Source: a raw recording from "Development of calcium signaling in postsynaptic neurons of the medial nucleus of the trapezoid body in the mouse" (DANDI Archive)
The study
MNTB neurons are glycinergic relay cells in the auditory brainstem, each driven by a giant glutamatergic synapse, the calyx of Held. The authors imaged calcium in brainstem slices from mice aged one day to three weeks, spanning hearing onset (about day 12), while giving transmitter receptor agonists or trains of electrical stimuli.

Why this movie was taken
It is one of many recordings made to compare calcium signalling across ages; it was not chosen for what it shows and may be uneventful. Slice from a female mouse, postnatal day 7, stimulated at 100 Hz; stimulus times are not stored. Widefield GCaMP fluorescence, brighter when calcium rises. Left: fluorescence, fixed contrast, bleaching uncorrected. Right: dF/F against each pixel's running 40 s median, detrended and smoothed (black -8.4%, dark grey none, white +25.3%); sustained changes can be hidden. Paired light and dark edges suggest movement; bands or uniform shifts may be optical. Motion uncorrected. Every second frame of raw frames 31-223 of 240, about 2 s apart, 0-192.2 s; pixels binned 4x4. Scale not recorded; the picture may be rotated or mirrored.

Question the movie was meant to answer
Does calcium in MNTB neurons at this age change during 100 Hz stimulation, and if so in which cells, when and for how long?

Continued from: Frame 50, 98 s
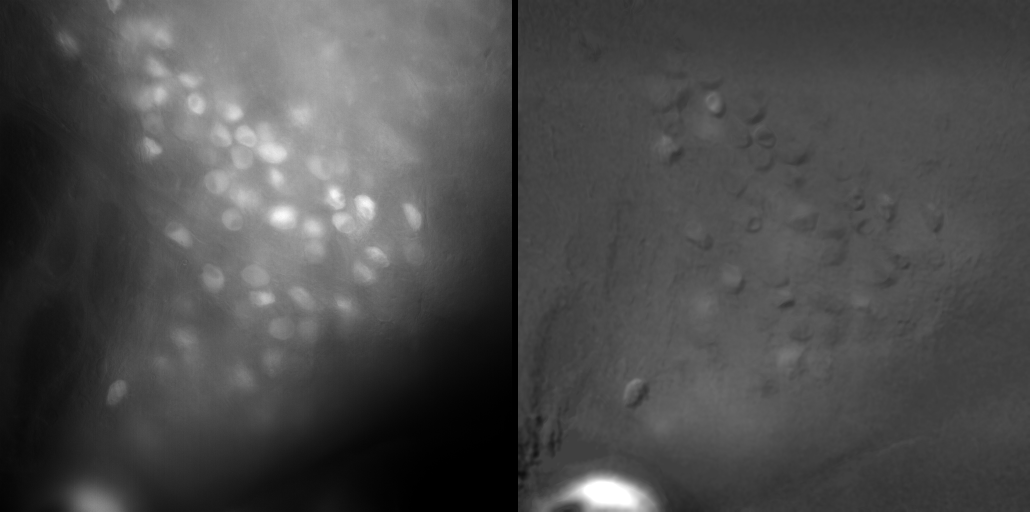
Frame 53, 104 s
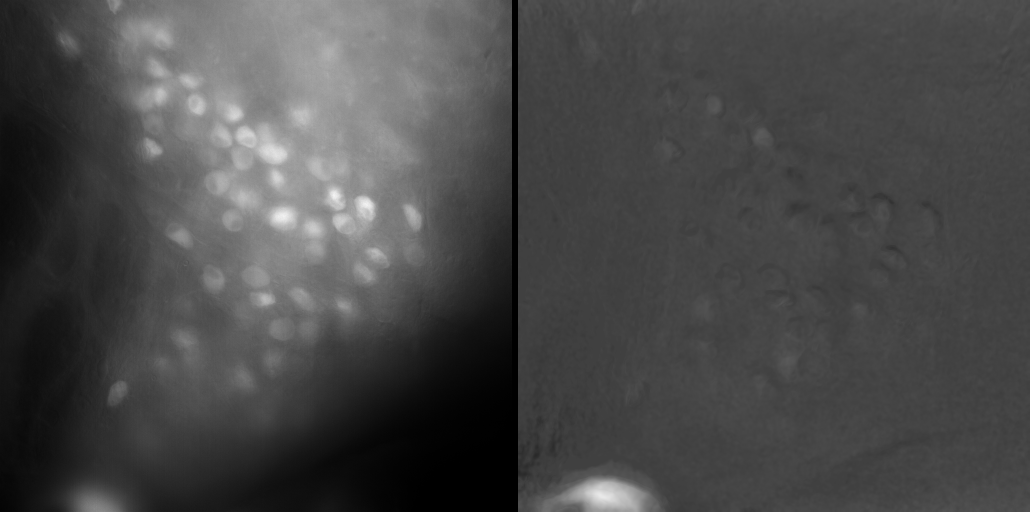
The population calcium response subsides into a slow tail, as clearance and GCaMP decay bring the nucleus back toward rest. Somata and surrounding tissue fall from about 3% to about 1% above their earlier level, so the shared rise has lasted roughly 10-12 s from first appearance. The glow below the nucleus is mostly lost by 102 s along with it. The lower soma and the one at the fibre-rich edge return almost to their surroundings.

Two upper somata and a blurred, probably deeper one low in the nucleus stay several percent above their surround, suggesting slower clearance or continuing activity. A further upper soma keeps rising and is evenly light by 104 s. Delayed release from stores or firing after the train could do that.

Movement makes these late signals less certain than the shared rise. Between 100 and 102 s the slice shifts more than it did during the response: the isolated cell's edges fade, and several somata on the side away from the fibres gain dark rims. A slight change of focus could therefore sustain or exaggerate contrast in individual cells.

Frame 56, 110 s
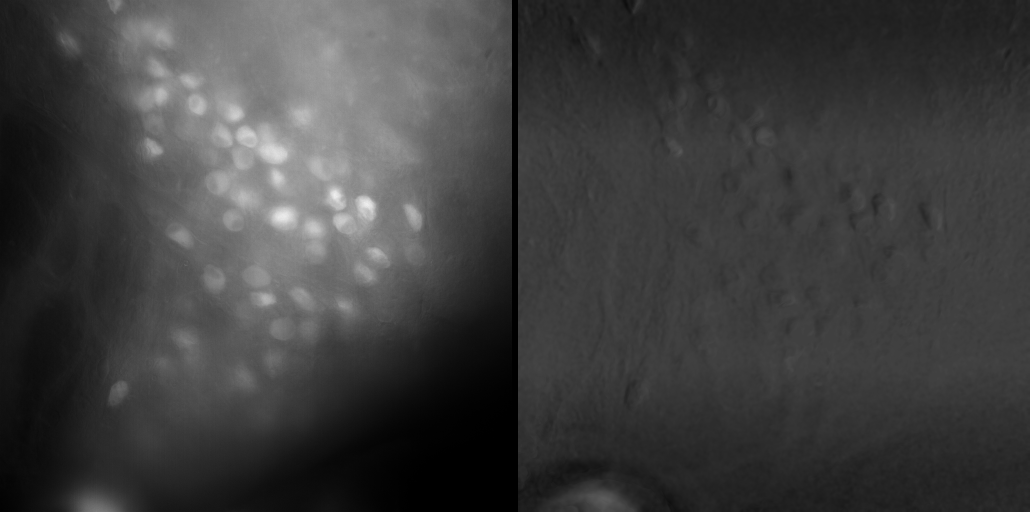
The MNTB neurons settle after the population response, and no new calcium entry appears. The shared rise is essentially gone by 106 s. The two upper somata and the blurred low one that stayed raised now fade slowly, and the upper soma that rose late is brightest near 104-106 s before shrinking to a faint outline. Slow clearance with GCaMP decay would produce such tails, perhaps after larger loads or continued firing in those cells. Part of their contrast also changes with new edges, so refocusing contributes and their true duration is uncertain.

From 108 s, the isolated cell and several somata gain dark rims facing the fibres, some with light rims opposite, and fibre texture sharpens. The slice is therefore probably sliding away from the fibre-rich side. The bright body at the lower border stays bright in raw fluorescence while fading in dF/F, probably because the running baseline has caught up; a sustained calcium rise could be hidden likewise. Darkening at opposite margins by 110 s crosses cell-free tissue and is probably optical.

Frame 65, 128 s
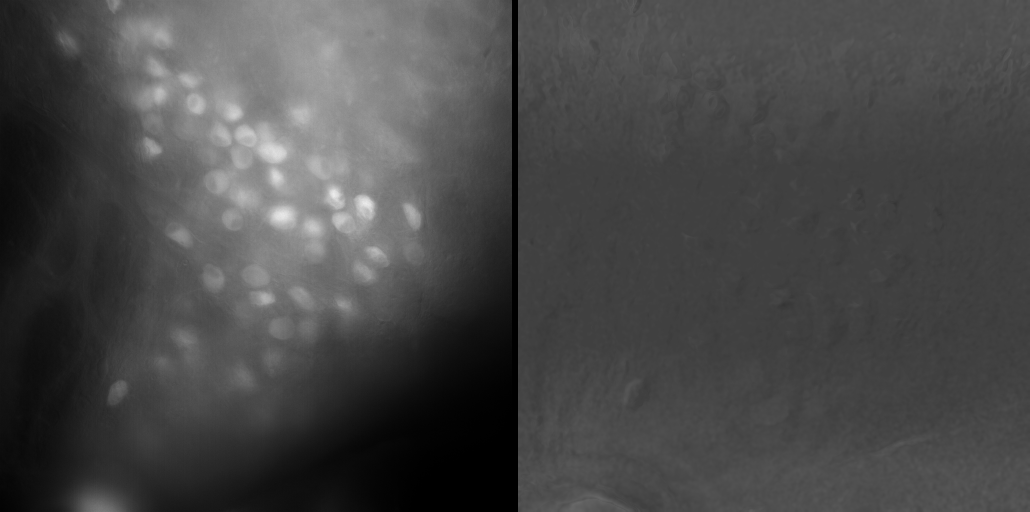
The MNTB neurons pass 18 s without a convincing new calcium rise, and the nucleus does not repeat the shared response of 92-96 s. A 100 Hz train that loaded the cells once should probably do so again if repeated, so no second effective train seems to arrive, unless depressed release leaves a response too small to detect.

Movement dominates instead. At 112 s most somata, including the isolated one, show strong dark rims facing the fibres, some with light rims opposite. These weaken by 116 s and are largely gone by 122 s, as the slice drifts back toward the fibres. The late-responding upper soma keeps a faint light body until 116 s, but it has a dark edge and fades with its neighbours' rims, so any remaining calcium there cannot be separated from displacement. Faint light crescents at 124 s mostly vanish by 128 s.

The somata keep their resting brightness in raw fluorescence apart from gradual dimming, which argues against a large sustained load hidden by the running baseline. The changing margin bands cross cell-free tissue and are probably optical.

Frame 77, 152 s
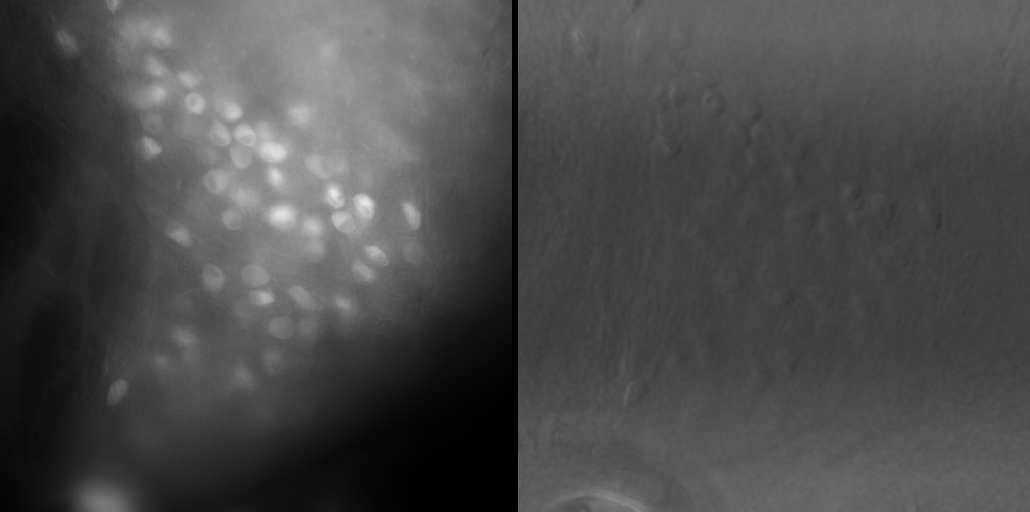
The MNTB neurons pass another 24 s without a convincing calcium rise, and the shared response of 92-96 s is not repeated. A second 100 Hz train that made these cells fire repeatedly should again brighten the nucleus and then let it decay, but no such sequence occurs.

The clearest cellular change, at 144 s, is probably movement. Most somata, including the isolated cell, carry light rims on the side away from the sparsely populated tissue and dark rims opposite, as if the slice slid that way. These are almost gone by 148 s. By 152 s, weaker edges return in a different arrangement, with a thin dark streak beside one outer soma and sharper texture on the fibre-rich side, suggesting sideways motion.

The object at the lower border also seems to shift or refocus: its dark patch at 132-136 s gives way to concentric rings, so it may be tugging on the slice. Margin bands darken, then lighten, across cell-free tissue and are probably optical. Small or brief calcium responses could still be hidden.

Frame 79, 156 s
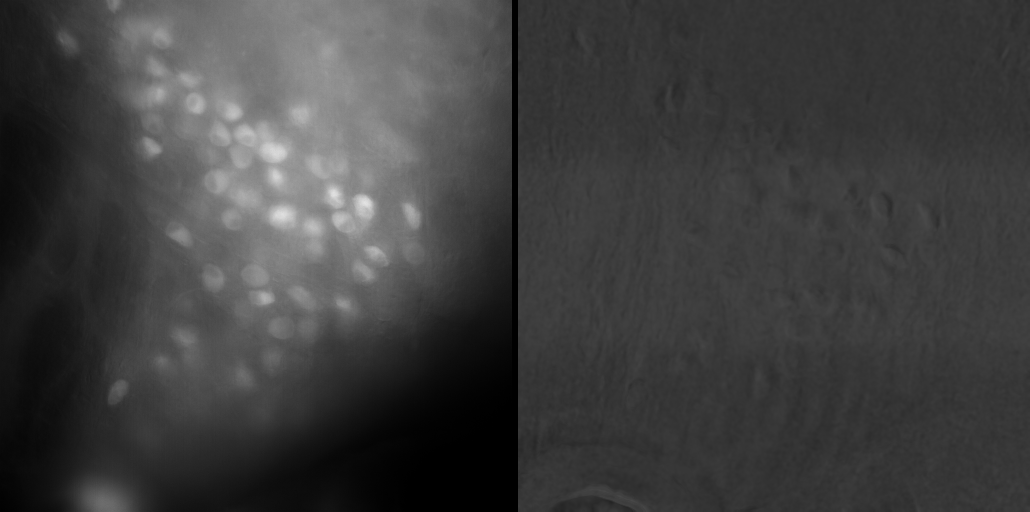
The MNTB neurons show no convincing calcium rise over these 4 s, and the edges around their somata instead change direction from one frame to the next. At 154 s several have dark rims on the side away from the sparsely populated tissue and light streaks opposite, as if the slice slid toward that tissue. By 156 s, outer somata instead carry dark rims facing away from the fibres, beside faintly light bodies, which suggests a sideways shift toward the fibres. Calcium entering during a 100 Hz train should brighten whole somata and outlast such a switch.

One blurred, probably deeper soma low in the nucleus becomes faintly light at 156 s. A small calcium rise is possible, but it has an adjoining dark edge and appears with its neighbours' new edges, so displacement or refocusing is likelier. The light margins are gone by 154 s, then turn darker than the middle of the field by 156 s, across cells and cell-free tissue alike, so this is probably optical rather than calcium clearance.

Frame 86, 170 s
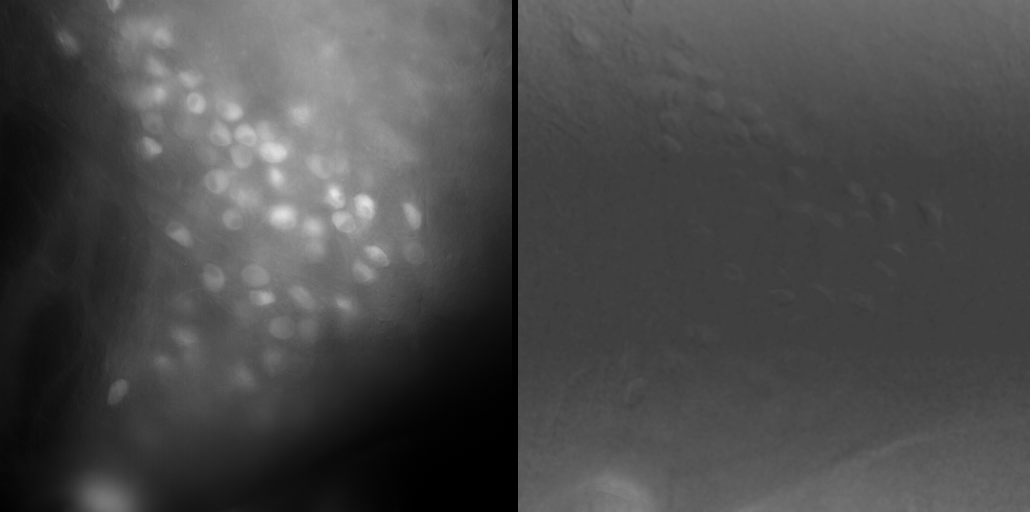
The MNTB neurons pass another 14 s without a convincing calcium rise, so there is no sign of a second 100 Hz train loading them. The blurred soma low in the nucleus stays faintly light until about 160 s and is lost as the edges around its neighbours change direction by 164 s, so displacement or refocusing remains likelier than calcium entry and clearance.

By 166 s most somata, including the isolated one, carry light rims on the side away from the sparsely populated tissue and dark rims opposite. The slice has therefore probably slid that way, as at 144 s. These rims weaken at 168 s and are faint by 170 s, without leaving any soma raised as a whole. A curved light line in the dim tissue beyond the nucleus emerges from about 158 s and outlines no cell, so it is probably a shifting tissue border or object. The margins brighten, darken and brighten again within 6 s across cell-free tissue, too unselectively for calcium signalling.

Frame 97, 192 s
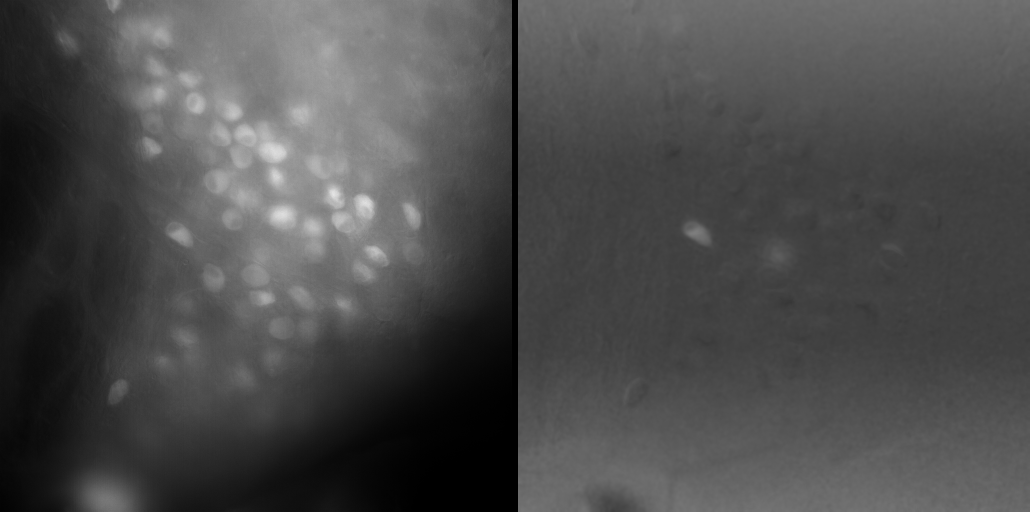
One MNTB neuron at the fibre-rich edge of the cluster now loads with calcium on its own. Its whole soma starts to brighten at about 184 s and climbs steadily to nearly 10% above its earlier level by 192 s, also in raw fluorescence, without a dark partner edge. The edges around other cells, strong at 180-184 s, have mostly faded by 188 s, so movement does not explain it. A round, blurred glow deeper in the cluster grows over the same seconds by about 5% and levels off, probably an out-of-focus cell whose calcium also rises.

This differs from the response at 92-96 s. The edge soma is the one that rose late and briefly at 96 s, but its climb now lasts 8 s and the rest of the nucleus stays flat. Calcium entry or store release is outpacing clearance in this cell without a shared drive. Spontaneous firing, input from a few axons or failing calcium control in a stressed cell all remain possible; a second train that recruited the nucleus is unlikely. The brightening margins cross cell-free tissue and are probably optical.

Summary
At postnatal day 7, most MNTB neurons should already be dominated by one calyx of Held. Released glutamate depolarizes them, calcium enters through NMDA receptors and voltage-gated channels, and pumps, exchangers and mitochondria clear it. From 0 to 90 s no soma showed a convincing calcium rise. A field-wide fall at 6 s was probably optical, and paired edges that changed direction, strongly at 40 s, point to slice movement.

At 92 s fluorescence rose across the nucleus within one 2 s step. Somata and the tissue between them reached about 9% above their prior level at 94-96 s, fell to about 3% at 98 s and were near rest by 104-106 s. About a dozen somata rose at least 3% beyond their surround. A lower soma recovered within seconds, one at the fibre-rich edge joined only at 96 s, and a few upper or deeper ones stayed raised longer. The slice moved little during the rise. This was probably the response to the 100 Hz train.

No second shared response followed. From 184 s the same fibre-edge soma climbed alone by nearly 10%, with a blurred, probably deeper cell rising about 5%. Neither had recovered when the movie ended.

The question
Yes, probably. Calcium rose through most of the nucleus from 92 s, peaked at 94-96 s and largely recovered over about 10-12 s. About a dozen somata clearly exceeded the shared rise; for the rest, light from out-of-focus neurons and neuropil hides what each cell did.

Stimulus times are not stored, but four other recordings from this dataset, three at day 7 and one at day 14, also rise sharply at about 90-94 s. I therefore infer a train starting around 90-92 s. The movie cannot separate calyx-driven responses from direct electrical excitation, or exclude some optical contribution. Movement, 2 s sampling and the running baseline could hide small, brief or sustained responses. The rise at 184-192 s is probably not a second population response.

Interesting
1. Recovery differs between neighbours after the shared rise: some somata lose their excess by 98 s, others keep it beyond 104 s, and one upper soma peaks only near 104-106 s. This could mean different loads, clearance, store release or continued firing. I am fairly confident of the differences at 96-98 s, less so after the slice shifts at 100-102 s. Faster two-photon imaging with a calcium-insensitive reference dye, repeated trains and store depletion would test this.

2. One fibre-edge neuron responds late at 96 s and then rises alone from 184 s. Spontaneous firing, selective input or failing calcium control could explain it. I am confident of the rise, not its cause. Longer recordings with stimulus markers, glutamate receptor blockers, tetrodotoxin and a viability dye would separate these.

3. Much of the response lies between and below the visible somata, and a bright body appears at the lower border just after it begins. Neuropil, deeper neurons or glia may be active, while the body's glow or tissue distortion may add to the signal locally. That the rise precedes the bright body is clear; its cellular source is not. Cell-specific GCaMP with optical sectioning, and glutamate receptor block, would help.

